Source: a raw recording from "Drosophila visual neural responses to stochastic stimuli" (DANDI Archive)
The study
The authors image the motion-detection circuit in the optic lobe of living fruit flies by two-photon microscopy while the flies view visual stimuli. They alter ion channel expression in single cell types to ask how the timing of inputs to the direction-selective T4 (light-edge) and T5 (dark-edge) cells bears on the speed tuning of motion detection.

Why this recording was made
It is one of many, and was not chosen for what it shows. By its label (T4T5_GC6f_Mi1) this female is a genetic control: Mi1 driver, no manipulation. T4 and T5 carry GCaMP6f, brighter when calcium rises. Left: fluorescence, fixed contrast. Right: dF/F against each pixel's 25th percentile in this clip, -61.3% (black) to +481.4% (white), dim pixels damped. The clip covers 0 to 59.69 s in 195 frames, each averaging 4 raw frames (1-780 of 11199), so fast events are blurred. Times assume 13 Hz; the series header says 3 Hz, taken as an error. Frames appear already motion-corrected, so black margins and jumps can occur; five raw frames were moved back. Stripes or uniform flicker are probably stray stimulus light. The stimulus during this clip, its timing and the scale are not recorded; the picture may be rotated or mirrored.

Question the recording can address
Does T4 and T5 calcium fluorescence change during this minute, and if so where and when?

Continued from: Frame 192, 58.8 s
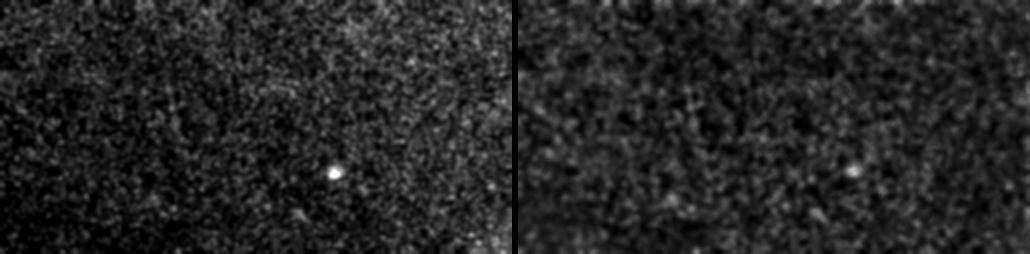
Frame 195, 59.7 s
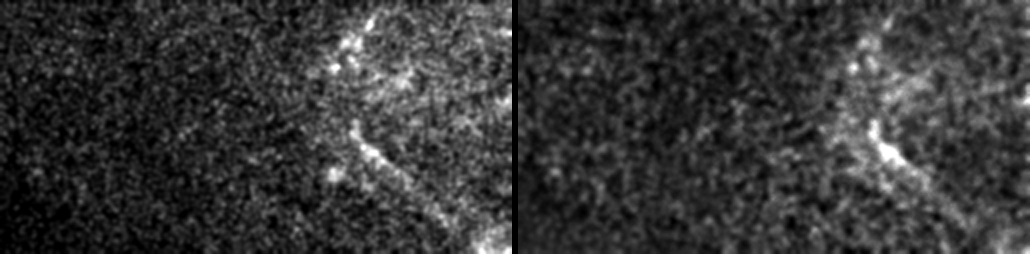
The T4/T5 population begins another strong response just as the clip ends, about 14 s after the fourth began. A weak glow at the field edge on the brighter side at 59.1 s becomes a branched patch by 59.4 s. By 59.7 s most of that patch has dimmed, while a long oblique process, probably an axon branch or the edge of a layer, flares nearer the dimmer neuropil. Swellings light up beyond it, with haze across the brighter neuropil. Fluorescence and dF/F agree, and the dimmer side stays quiet.

Activity starts in the brighter neuropil as in the first two bouts, and field-wide light is rising as it did in the first and third, so a light edge is again the likely cause. Yet only about a fifth of the area lit so far was lit in the first bout, so its direction is not settled by three frames.

Some tissue movement accompanies it: the persistent spot broadens and dims at 59.4 s, only partly recovers at 59.7 s and loses its dF/F while barely moving, which suggests a small focal change. That could distort the pattern without creating it, and the decay that would show how it ends falls after the clip.

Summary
T4 and T5 cells compare signals from neighbouring points in space and, in other work, respond most strongly to one direction of motion. Depolarization admits calcium and brightens GCaMP6f. Here the T4/T5 neuropil rested near baseline between short bouts of travelling signal. In the first (about 11.1 to 13.8 s) and second (23.4 to 25 s), compact swellings, probably axon terminals, lit up first, then neighbouring branches and strands toward the dimmer neuropil. The third (32.6 to 35.7 s) and the weaker fourth (about 45 to 47.5 s) ran the other way, from strands to branched clusters in the brighter neuropil. A strong fifth began at 59.1 s and was cut off. Uniform light over the field, probably stray light from the screen, rose with the first, third and fifth bouts and fell with the second and fourth. Light and dark edges sweeping one way, then back, would explain this; the stimulus itself is not recorded.

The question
Yes. Raw fluorescence and dF/F rise together near 11 to 14, 23.4 to 25, 32.6 to 35.7, 45 to 47.5 and from 59.1 s. The changes lie in local, shifting groups of processes, shown by the strip and terminals at 12.3 s, the edge cluster at 24.3 s, the swellings at 35.1 s, the branched cluster at 46.8 s and the oblique process at 59.7 s; 0.0 s shows rest. Most of this is probably calcium. Lit processes generally fade in place, often losing about half or more of their signal per 0.3 s, persistent spots mostly hold position, and other flies of the dataset respond at the same times, as a shared stimulus requires and chance movement does not. The uniform steps in brightness are a separate effect: they add about equally in dim and bright tissue and are probably not calcium. T4 versus T5 can only be guessed from the light level, and layers cannot be assigned.

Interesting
First, direction seems to select the processes. About 38% of the area lit in the second bout was lit in the first, and about two thirds of the fourth bout's in the third, but the first or second and the third or fourth shared little more than chance, or less. Opposite-tuned cells driven by opposite edges would do this; the same tissue moving back through focus would not. I am fairly confident of the pattern and less so of the cause. Align the bouts to the stimulus record and compute direction indices for each process.

Second, light level and bouts go together. If the steps are screen light, the first, third and fifth bouts should be mainly T4 and the second and fourth mainly T5. Related work assigns T4 and T5 regions by their response to light versus dark edges [PMC10522332]. I am moderately sure. The stimulus log, or imaging T4 or T5 alone, would settle it.

Third, two compact bright structures persist through quiet periods, and the stronger one changes near 25 s as one fades and the other grows. Slow focal drift of indicator-rich processes is likely, and their dF/F often changes with small displacements, but weak activity is not excluded. A calcium-insensitive red marker in T4/T5 would separate the two.

